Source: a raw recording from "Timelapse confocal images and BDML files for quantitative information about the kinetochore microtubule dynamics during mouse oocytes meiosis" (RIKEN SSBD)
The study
The authors film live mouse oocytes in meiosis I to examine how Aurora B/C kinase and PP2A-B56 phosphatase regulate kinetochore-microtubule attachment.

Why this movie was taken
It is one of several recordings made to follow kinetochores and chromosomes in an experiment with the Aurora B/C inhibitor AZD1152. The archive labels every oocyte in the series as treated, but controls may be included, so this oocyte's treatment is unconfirmed; dose and time of addition are unknown. Green is mEGFP-CENP-C (kinetochores); red is H2B-mCherry (chromosomes). Microtubules are not labelled. Single panel, maximum projection of 17 planes 1 µm apart, so depth is lost; 30 µm field around the chromosomes, not the whole oocyte; 0.059 µm per pixel (enlarged 2x). There are 151 consecutive time points in 5 joined segments; interval and real times are unknown. The file order was reversed so that the movie plays forwards (inferred). The field seems to be re-centred during imaging: sudden whole-field shifts are probably not chromosome movement, and chromosomes can leave the volume. Planes were smoothed, with fixed contrast and no registration or bleaching correction; faint speckle is noise.

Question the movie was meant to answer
How do the chromosomes and their kinetochores change in arrangement and position over time in this oocyte?

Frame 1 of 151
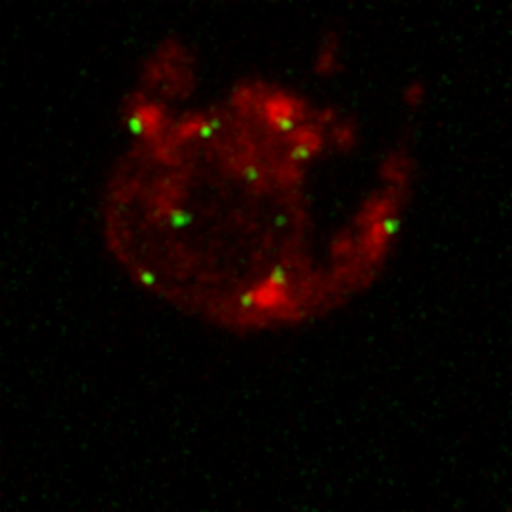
A fully grown mouse oocyte holds 20 bivalents, each a pair of homologous chromosomes joined by crossovers and cohesin. In meiosis I the two sister kinetochores of each homolog act as one unit, so a bivalent should eventually attach to opposite spindle poles through two kinetochore units. Early attachments are often wrong. In other work, Aurora B/C phosphorylates outer kinetochore proteins to loosen microtubules, while PP2A-B56 opposes it and lets attachments stabilise as bivalents stretch. AZD1152 would tip that balance, though whether this oocyte received it is unconfirmed. Microtubules are unlabelled, so attachment must be inferred from CENP-C and H2B positions.

The oocyte now appears to be in prophase I arrest, or only just leaving it. H2B forms diffuse chromatin curving around a rounded territory roughly 18 µm across, with no separate, compact bivalents. The dark hollows inside are probably nucleolus and chromatin-poor nucleoplasm. About a dozen CENP-C foci are scattered through this territory, many beside dense H2B patches that are probably pericentromeric heterochromatin. That is fewer than the 40 homolog kinetochores expected, so centromeres are probably clustered, overlapping in projection or outside the imaged volume. Nothing shows poleward or plate-like order, as expected before a spindle forms.

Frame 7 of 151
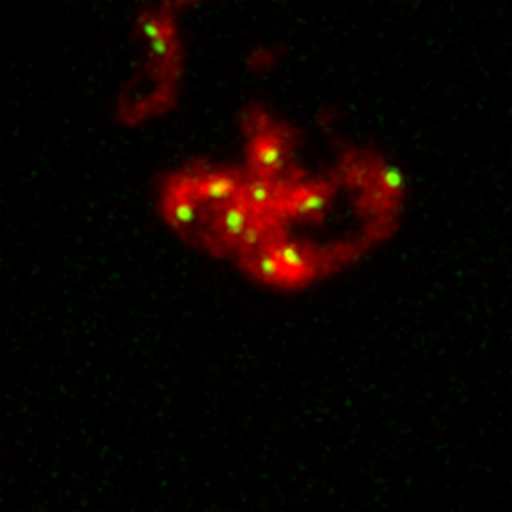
The oocyte is probably resuming meiosis: the nucleolus dissolves, the nuclear envelope breaks down and chromatin condenses inward, as Cdk1 drives in other oocytes. Neither envelope nor nucleolus is labelled, so this is inferred from H2B. The chromatin kept its broad rounded layout through frame 5. The large hollow, probably the nucleolus, had shrunk by frame 6 and was gone by frame 7, leaving a main mass roughly 14 µm wide and visibly shallower. H2B is also brighter, consistent with compaction, though overlap in projection contributes.

CENP-C foci moved inward with the chromatin rather than independently, so this looks like collapse of their support, not clear spindle pulling. A strand carrying two foci about 1 µm apart, joined to the mass at frame 6, now lies apart from it. It may be one or more bivalents, or stay connected outside the imaged volume. Only about twelve foci are visible, and individual bivalents are still unresolved.

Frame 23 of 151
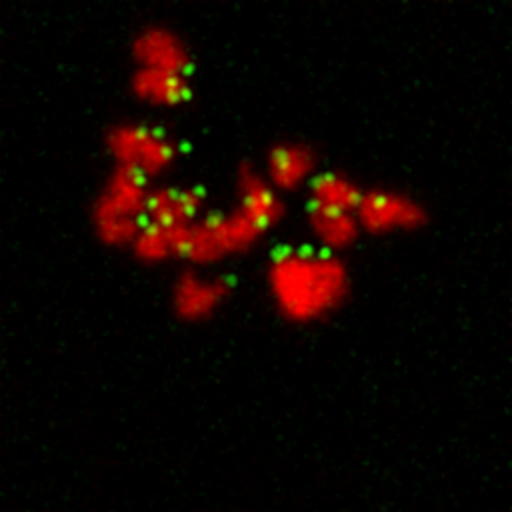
The oocyte has condensed its chromatin into compact chromosomes and turned its kinetochores inward, probably as prometaphase spindle assembly begins. By frames 10-12 chromatin had spread into roughly parallel, elongated strands with CENP-C biased toward one end; by frame 15 the kinetochores were grouped ahead of trailing arms. That polarity suggests pulling on kinetochores, though chromatin drag cannot be excluded.

By frames 18-20 the arms had shortened and CENP-C lined an open central region, and now many kinetochores face it with arms outward. In other mouse oocytes, a similar arrangement forms around a microtubule mass: kinetochores contact its surface while chromokinesins push arms out. Such lateral contacts would not yet mean biorientation.

About 35 CENP-C foci are now distinguishable, supporting earlier clustering, though better volume coverage may contribute. The re-expansion by frame 10 means the frame 7 "collapse" was transient or exaggerated by incomplete coverage. Several chromosome groups still overlap, and no metaphase plate exists.

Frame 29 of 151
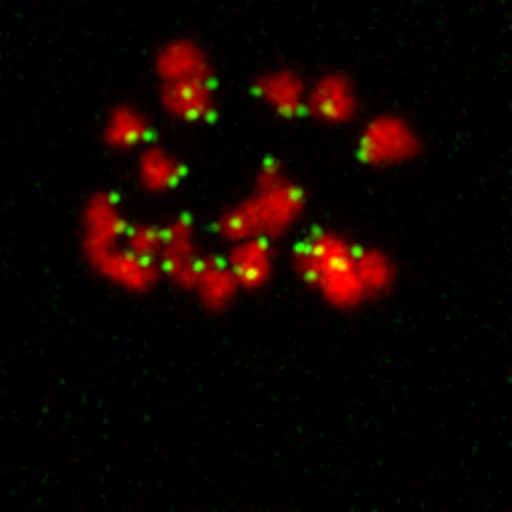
The oocyte is spreading its bivalents around an open interior, consistent with early prometaphase, when bivalents sit on the outside of a growing microtubule mass. Three bivalents opposite the crowded arc travelled outward steadily, about 4-5 µm, while that arc and the bright neighbouring cluster moved much less. This unequal motion is not re-centring, though a rotating shell would look similar in projection. Overlapping pairs also came apart, and the overall span stayed near 16-20 µm, so chromosomes redistributed rather than dispersing.

Several isolated bivalents show two CENP-C foci roughly 1-2 µm apart on their inward side, with chromatin behind. That favours lateral contact with the inferred microtubule mass plus arm ejection, not stable biorientation. In other mouse oocytes, such a layout matures into a belt around the spindle. One elongated chromatin body has foci near both ends, about 3.5-4 µm apart, but extra foci suggest overlapping bivalents. Nearly 40 foci are now countable, so most homolog kinetochores are probably in view.

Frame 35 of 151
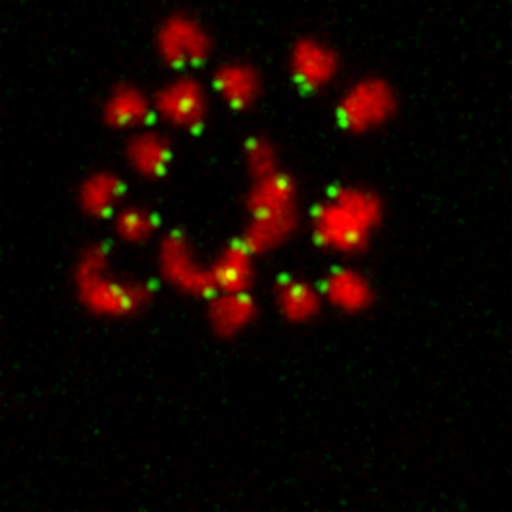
The bivalents are separating from one another and spacing out around the inferred microtubule mass, a stage consistent with early prometaphase belt formation. The bright cluster loosened around frames 31-33, releasing two bivalents with inward-facing CENP-C pairs; the crowded arc opposite resolved too. The ring became rounder, growing from about 16 to 19.5 µm along one axis with little change along the other. This fits arm ejection plus sliding of kinetochores over the surface, though rotation could contribute.

One arched bivalent along the interior has kinetochores at both tips, about 4 µm apart, while others keep pairs 1-2 µm apart. A second, outer arch carries four foci, so it is probably two overlapping bivalents. The inner elongated chromatin now looks like two overlapping bivalents, each probably spanning about 4 µm. Some may be beginning to stretch, but viewing angle matters: one outer bivalent's kinetochores parted to about 2 µm, then closed to 0.5 µm. That reversal argues against stable biorientation there, unless it turned in depth. About 39 foci are visible, and there is still no plate.

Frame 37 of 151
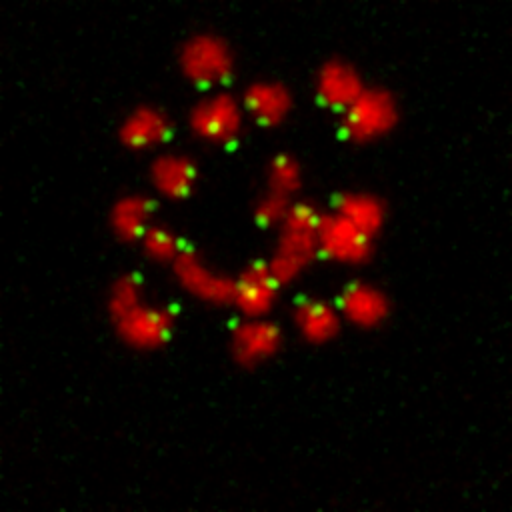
The bivalents are still rearranging around the inferred microtubule mass, and this supports the earlier reading that the inner elongated chromatin is two overlapping bivalents. They have now partly separated: one kinetochore of the innermost moved about 1.5-2 µm into the open interior relative to neighbours. Their kinetochores stay roughly 4 µm apart, as expected for bivalents spanning the mass lengthwise. Spindle tension is possible, but without microtubules end-on attachment cannot be shown.

The ring narrowed from about 19 to 17.5 µm across as one side approached the other, while its length barely changed. This differential motion exceeds the shared drift; shell rotation or sliding along microtubules could explain it. Two outer bivalents met, each with CENP-C pairs opening from about 0.7 to 1 µm, too little to call stretching.

The outer arch still carries four foci. Many pairs still face inward, with no plate.

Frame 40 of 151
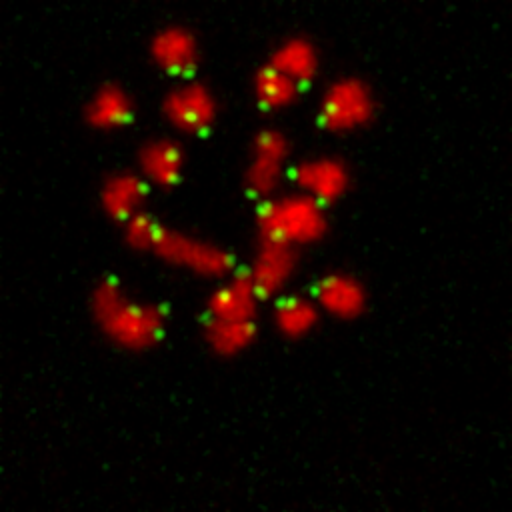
The bivalents are still exchanging neighbours around the inferred microtubule mass, but more now show kinetochores apart along the chromosome, suggesting that some are trying out contacts toward opposite ends. The shell stays about 17 by 19 µm despite a shared drift, so this is rearrangement rather than expansion.

The two outer bivalents that met by frame 37 have separated, so that meeting was transient. One crossed to a new neighbour as its CENP-C pair opened from about 1 µm to 2-2.5 µm, perhaps from opposing pulls, though turning in depth would look similar. The arched bivalent along the interior's lower edge straightened into a rod, its kinetochores going from roughly 4 to 4.5-5 µm apart. This makes it a good candidate for axial tension. The innermost bivalent stays near 3.5 µm.

The bright cluster loosened: one bivalent came clear, keeping its kinetochores about 2.5 µm apart, while the other moved inward over an elongated neighbour. Many pairs elsewhere still face inward, so congression to a plate has not begun.

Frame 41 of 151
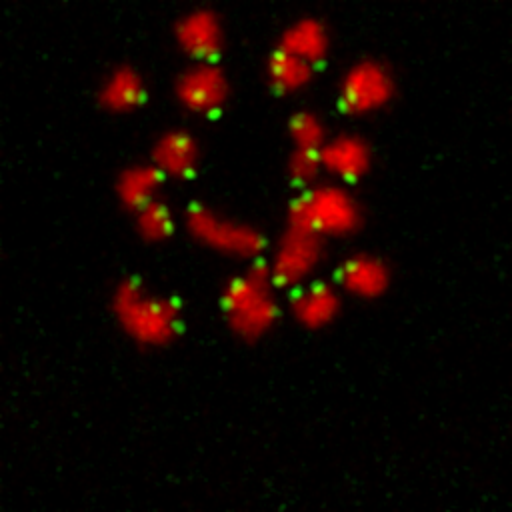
The bivalents now resolve into a complete set: I count about 40 CENP-C foci that can be paired into 20 bivalents, though some pairings within overlapping groups are provisional. The extra foci in the arched chromatin are thus best explained by two bivalents overlapping.

After allowing for a shared drift of about 1.3 µm, the rod-shaped bivalent moved 1-1.5 µm into the open interior, pulling clear of a short neighbour that keeps its own kinetochores about 1 µm apart. The rod's kinetochores stay about 4.5 µm apart, so it moved nearly as a unit without further stretching. This suggests a bivalent held at both ends while sliding along the inferred microtubule mass, but steady span alone does not prove biorientation.

Opposite it, the innermost bivalent shifted outward by about 1-1.5 µm, still spanning 3.5 µm, and now overlaps a neighbour's kinetochore. Opposing shifts across the shell could reflect partial rotation. The shell's size is unchanged and no plate is forming.

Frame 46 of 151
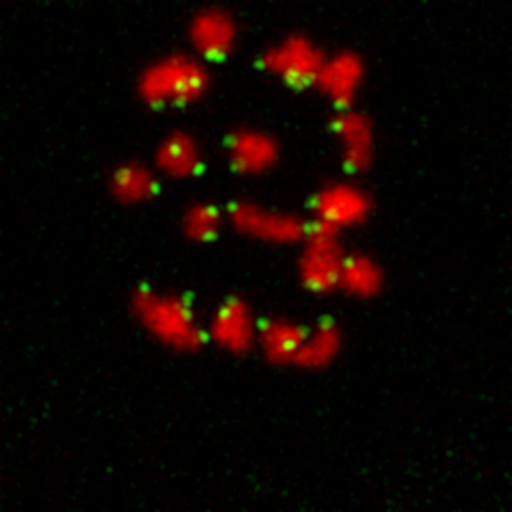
The bivalents are still sliding past one another around the inferred microtubule mass. A compact bivalent from the shell's edge crossed about 5-6 µm into the open interior, its CENP-C pair leading the chromatin, while its elongated neighbour ended up outermost. This directed movement suggests kinetochores drawn along microtubules across the near or far face, though shell rotation could contribute. Once clear of its neighbour, the travelling pair lies only about 1.5 µm apart, so moving inward did not require a stretched bivalent.

The elongated neighbour, formerly the innermost bivalent, spans about 3.4 µm both before and just after the two pass, then about 2.5 µm now, through relaxation or turning in depth. The foci mingle as the bivalents overlap at frames 42-43, so pairing there is uncertain. The rod keeps about 4.5 µm while tilting, consistent with sustained axial tension.

Elsewhere, one lower overlap resolved while upper bivalents crowded together. The array is now about 16 by 21 µm, possibly elongating, but no plate has formed.

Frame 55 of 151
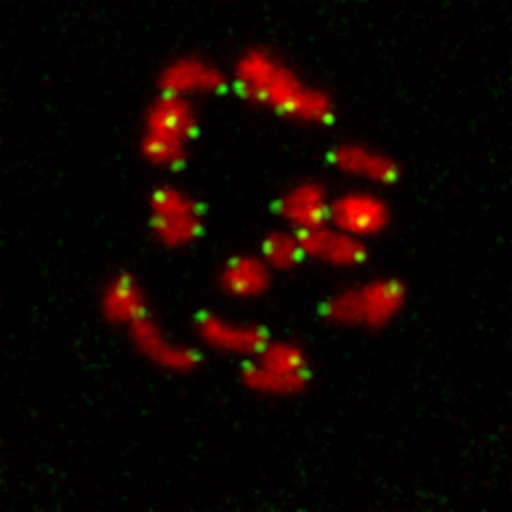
The bivalents are lining up along a shared axis, suggesting that the unlabelled microtubule mass is becoming bipolar. At frame 46 their CENP-C pairs pointed in mixed directions; now most lie roughly parallel across the array, many 2.5-4 µm apart. The upper outer bivalent shows this best: it turned by more than 45° by frame 49 as its kinetochores parted from 2.5 to over 4 µm, later settling near 3.6 µm. The compact bivalent that entered the interior reoriented more gradually. Its kinetochores opened from 1.6 to about 2.4 µm and moved to opposite sides, as expected when a lateral contact is replaced by opposing pulls, though tilt in depth could contribute.

The rod's span fell from 4.7 to about 3.6 µm, weakening the earlier reading of sustained tension and suggesting unstable attachments or tilt. Another compact bivalent left the lower cluster and crossed roughly 5 µm inward. The array remains about 17.5 by 20 µm, so alignment is preceding congression.

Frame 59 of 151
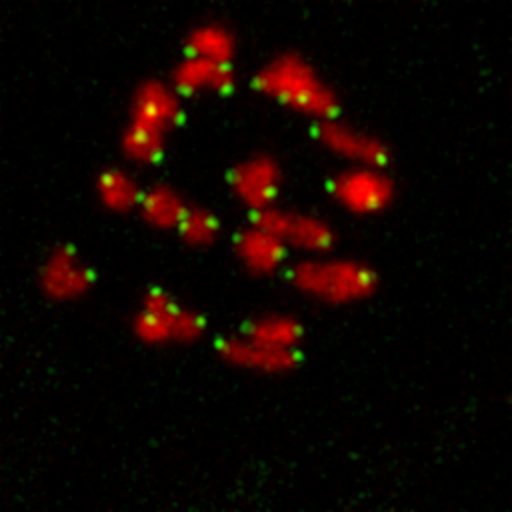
The bivalents still hold unstable attachments: some spread toward opposite poles while others abruptly lose span. Below the array, the curved bivalent shortened between frames 55 and 56, its CENP-C pair closing from about 4.2 to 1.6 µm as its chromatin became compact. Release at one kinetochore, then elastic recoil, would explain this, though turning in depth could mimic it. Its former neighbour drifted about 3 µm outward and is now isolated, kinetochores facing the array.

In the interior, a small bivalent crossed about 4-5 µm along the shared axis to the opposite group. Its kinetochores stayed near 1.7 µm apart, suggesting transport rather than stretching. The compact bivalent it passed turned toward that axis, opening from about 1.4 to 2.6 µm, while an elongated neighbour reached about 4.4 µm.

All 20 bivalents remain accountable, some pairings provisional. They still span some 17 µm without the outlier, so axial alignment has not yet produced a plate.

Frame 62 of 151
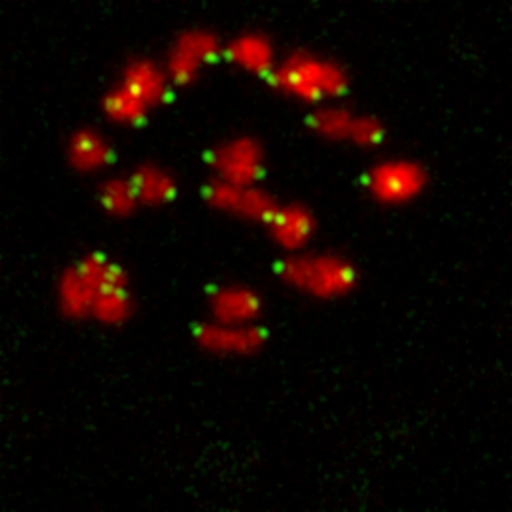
The bivalents are still trading positions along the inferred bipolar axis. Near the centre, the elongated bivalent and its compact neighbour slid past each other, ending about 3-5 µm further apart along that axis. Two of their CENP-C foci now nearly touch, so pairing is ambiguous. The smoother reading keeps the compact one near 2.2 µm and the elongated one near 4.6 µm; pairing each focus with the nearer chromatin would instead close the compact one to 1.5 µm, as if a kinetochore had let go. The interior bivalent above them opened steadily from about 2.4 to 3.1 µm, consistent with growing opposing pulls.

The outlier regained neighbours because it and the lower pair approached each other. They form a three-bivalent cluster, with their six kinetochores biased toward the array interior, so they probably remain laterally attached. Two stacked bivalents parted along the upper rim. The bright side bivalent moved outward while its span fell to 1.7 µm, one focus now over chromatin, suggesting tilt. The array spans about 21 by 19 µm, without congression.

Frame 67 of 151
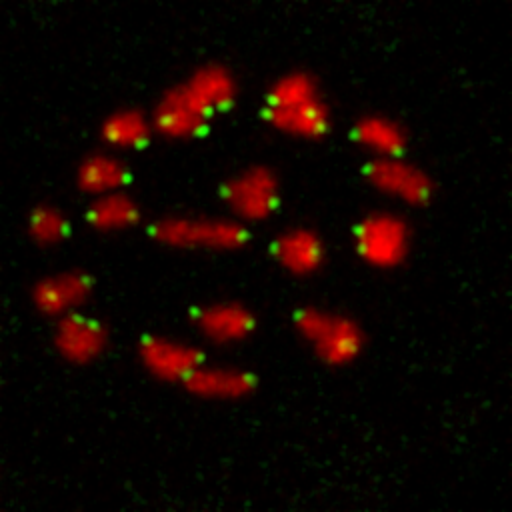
The bivalents are sorting into an end-to-end orientation along the inferred spindle axis, and bipolar pulling now looks stronger. The central elongated bivalent stretches to about 5.4 µm between its CENP-C foci, lies almost along the shared axis, and holds roughly 5-5.5 µm from frame 64. That is the best case yet for tension from both ends. Its compact neighbour stays near 2.3 µm.

The three-bivalent cluster broke up from frames 63-64. One member travelled about 4 µm along the array's edge, and its inward-facing pair opened to 3.3 µm, as expected when a lateral contact gives way to opposing pulls. A former cluster neighbour and the bright side bivalent still keep both kinetochores inward, only about 1 µm apart, so attachment is uneven. One outer bivalent is pinched at its middle in frames 63-65 and full again by frame 67, so its homologs stayed linked.

All 20 bivalents can be accounted for. The array widened from about 21.5 to 23.5 µm along the axis, perhaps from spindle elongation, without congression.

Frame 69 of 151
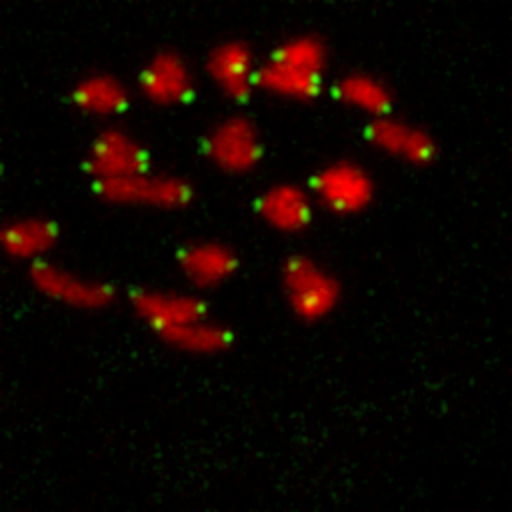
The bivalents are continuing to exchange inward-facing, probably lateral contacts for opposing pulls, and one converts abruptly. At the array's lower edge, the bivalent with both kinetochores inward at frame 67 opens its CENP-C pair from about 1 to 3.8 µm by frame 68 and 4.3 µm now. Its compact chromatin is drawn into a thin arch, its middle lagging outward, then straightens somewhat. That shape favours tension at both ends over simple turning, probably as end-on attachments form. The bright side bivalent follows more gradually, from about 1.1 to 2 µm.

Stretching does not hold bivalents at an equator. The central elongated bivalent slides about 2 µm along the axis relative to its neighbours, its span staying near 5 µm. Not all gain span: the lower side bivalent swings off-axis as its pair closes from 3.3 to 2.3 µm, through lost pull or tilt.

One outermost bivalent has moved outward and almost left the field, partly through drift. The array now spans at least 25 µm along the axis, consistent with further spindle elongation, without congression.

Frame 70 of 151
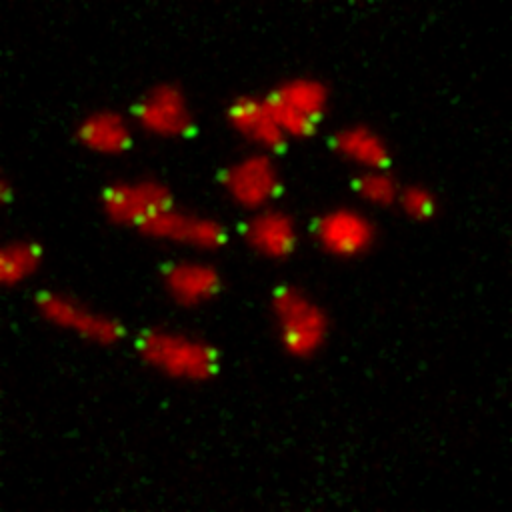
The spindle, inferred from bivalent alignment, is probably pulling harder on several bivalents, and one is now stretched almost to separation. At the array's outer side, a bivalent already narrowed at its middle opens its CENP-C pair from about 3.5 to 4.5 µm, and its H2B splits into two bodies with only about a quarter of their brightness left between them. The homologs stay aligned, so either their crossover link has become very thin or they have come apart and blur fills the gap. Their neighbours remain joined, which argues against general anaphase.

The lower arched bivalent straightens into a thin rod as its span grows from 4.3 to 5 µm, supporting end-on tension. An upper bivalent seems to open from 1.8 to 3.4 µm, though overlap leaves its pairing provisional.

The central elongated bivalent has reversed. After drifting outward over the previous two frames, it slides about 2 µm back toward its compact neighbour, beyond a shared drift of about 2 µm, at an unchanged 5 µm span. Pulls on it are therefore shifting while it stays stretched. The two lowest slide past each other. Tension still brings no congression.

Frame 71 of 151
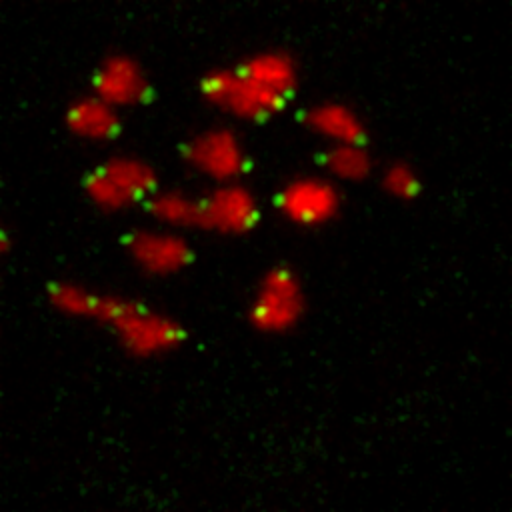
The spindle, still inferred, is moving bivalents along its axis, and the homologs that parted at frame 70 are separating further. Beyond the shared drift of about 2.5 µm, the outer homolog moved over 1 µm outward while its partner stayed with its neighbours. Their CENP-C span grew from about 4.5 to 5.7 µm and the H2B gap to roughly 1 µm, with only about a tenth of the bodies' brightness left in it. A broken crossover link would look like this, but so would a thread too thin to detect, and this bivalent's earlier pinch at frames 63-65 closed again. Other bivalents stay joined, so general anaphase has not begun.

The central elongated bivalent slid back about 3 µm further along the axis, overlapping its compact neighbour, and now appears to span about 6 µm. The lower rod also slid inward, over the two lowest bivalents, making its span ambiguous. The isolated lower bivalent turned roughly 45°, one kinetochore swinging while the other held place, so it now lies across the axis, perhaps after unequal loss of attachment. Two outer bivalents have mostly left the field, preventing a full count.

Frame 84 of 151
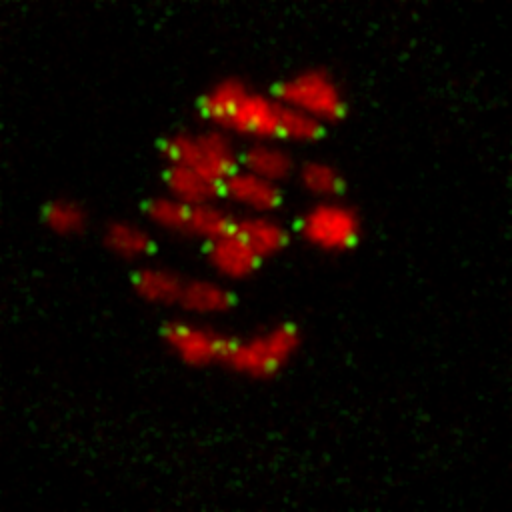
The spindle, still inferred, is beginning to gather its bivalents toward a shared midzone: the array shortened along the axis from about 24 µm at frame 77 to 18.5 µm now, with most bivalents parallel and CENP-C at opposite ends. This is partial congression; bivalents remain staggered, with no tight plate. About 36-38 foci are countable, so nearly all bivalents are back in view.

The homologs that parted at frames 70-71 probably remain linked: H2B between them recovered to about half the bodies' brightness by frames 73-75 as their CENP-C span fell to about 4.2 µm. The gap then reopened to 5.8 µm, and they still travel together. A stretched, barely visible connection fits, though tilt may contribute. A bivalent re-entering from the outer side also shows split H2B, spanning about 6.5 µm.

The bright side bivalent aligned and opened from 1.9 to 3.3 µm, suggesting opposing pulls. The isolated lower bivalent rejoined its neighbours, stretched to 3.8 µm by frame 80, then turned off-axis at about 2.3 µm, so its attachments probably remain unstable.

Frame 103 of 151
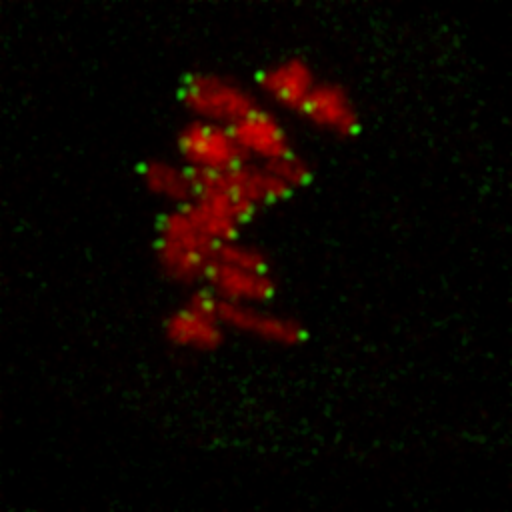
The spindle, still inferred, has gathered its bivalents into a rough, staggered band, but only after a setback. Axial spread grew from about 18.5 µm to 24 µm by frame 90 and was still 23-25 µm at frames 98-100, so the congression noted at frame 84 was partly reversed. By frame 103 it had fallen to about 13 µm, suggesting more balanced poleward pulls, though spindle rotation could contribute.

One lower bivalent caused much of the delay. It moved outward by frame 90, passed over a thin neighbour at frames 91-95, and then sat outermost with its CENP-C foci about 2-3 µm apart, on its inner or upper side by frames 97-100. That is not the end-to-end layout of a bioriented bivalent. After frame 100 it crossed inward over the thin neighbour. A compact body now lies about 4 µm beyond that neighbour on the opposite side of the band, most simply the same bivalent carried some 10 µm along the axis in three frames. It remained compact, so transport again ran ahead of stretching.

The widely separated outer homologs have been drawn closer to the rest, so their links may persist, but crowding prevents secure pairing. About 39 foci are countable. CENP-C remains staggered, with no anaphase separation.

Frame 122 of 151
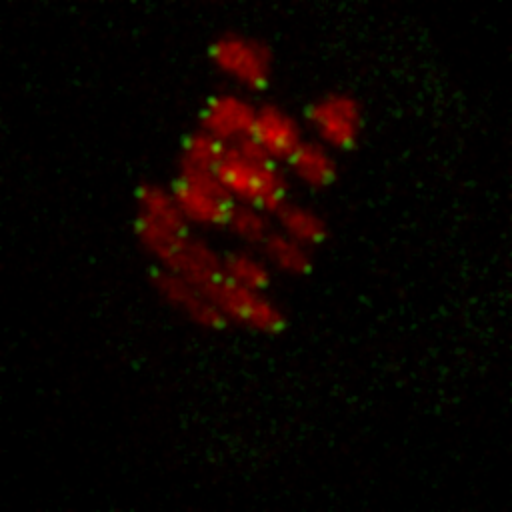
The bivalents are holding a loose midzone band rather than a settled plate, but the late-aligning one beside its lower end probably became bioriented. It overshot to the opposite side, standing about 7 µm from its thin neighbour at frame 104, and by frame 106 was compact, with its two CENP-C foci about 1 µm apart on one side. It then opened abruptly, to about 3.8 µm as a bowed body at frame 107 and about 5 µm as a thin body along the shared axis at frame 108. Both kinetochores were probably laterally attached or facing one pole until one captured the opposite pole. Congression followed: still stretched, it moved in over frames 109-112, and by frame 113 nothing remained outside there.

Balance elsewhere is temporary. Two bright bivalents at the opposite end came side by side by frames 113-116, but two isolated bivalents there now lie about 6 µm apart along the axis, probably the same pair pulled in opposite directions. Both keep foci at opposite ends, about 3 µm apart. Axial spread is about 13 µm, and no anaphase separation is visible.

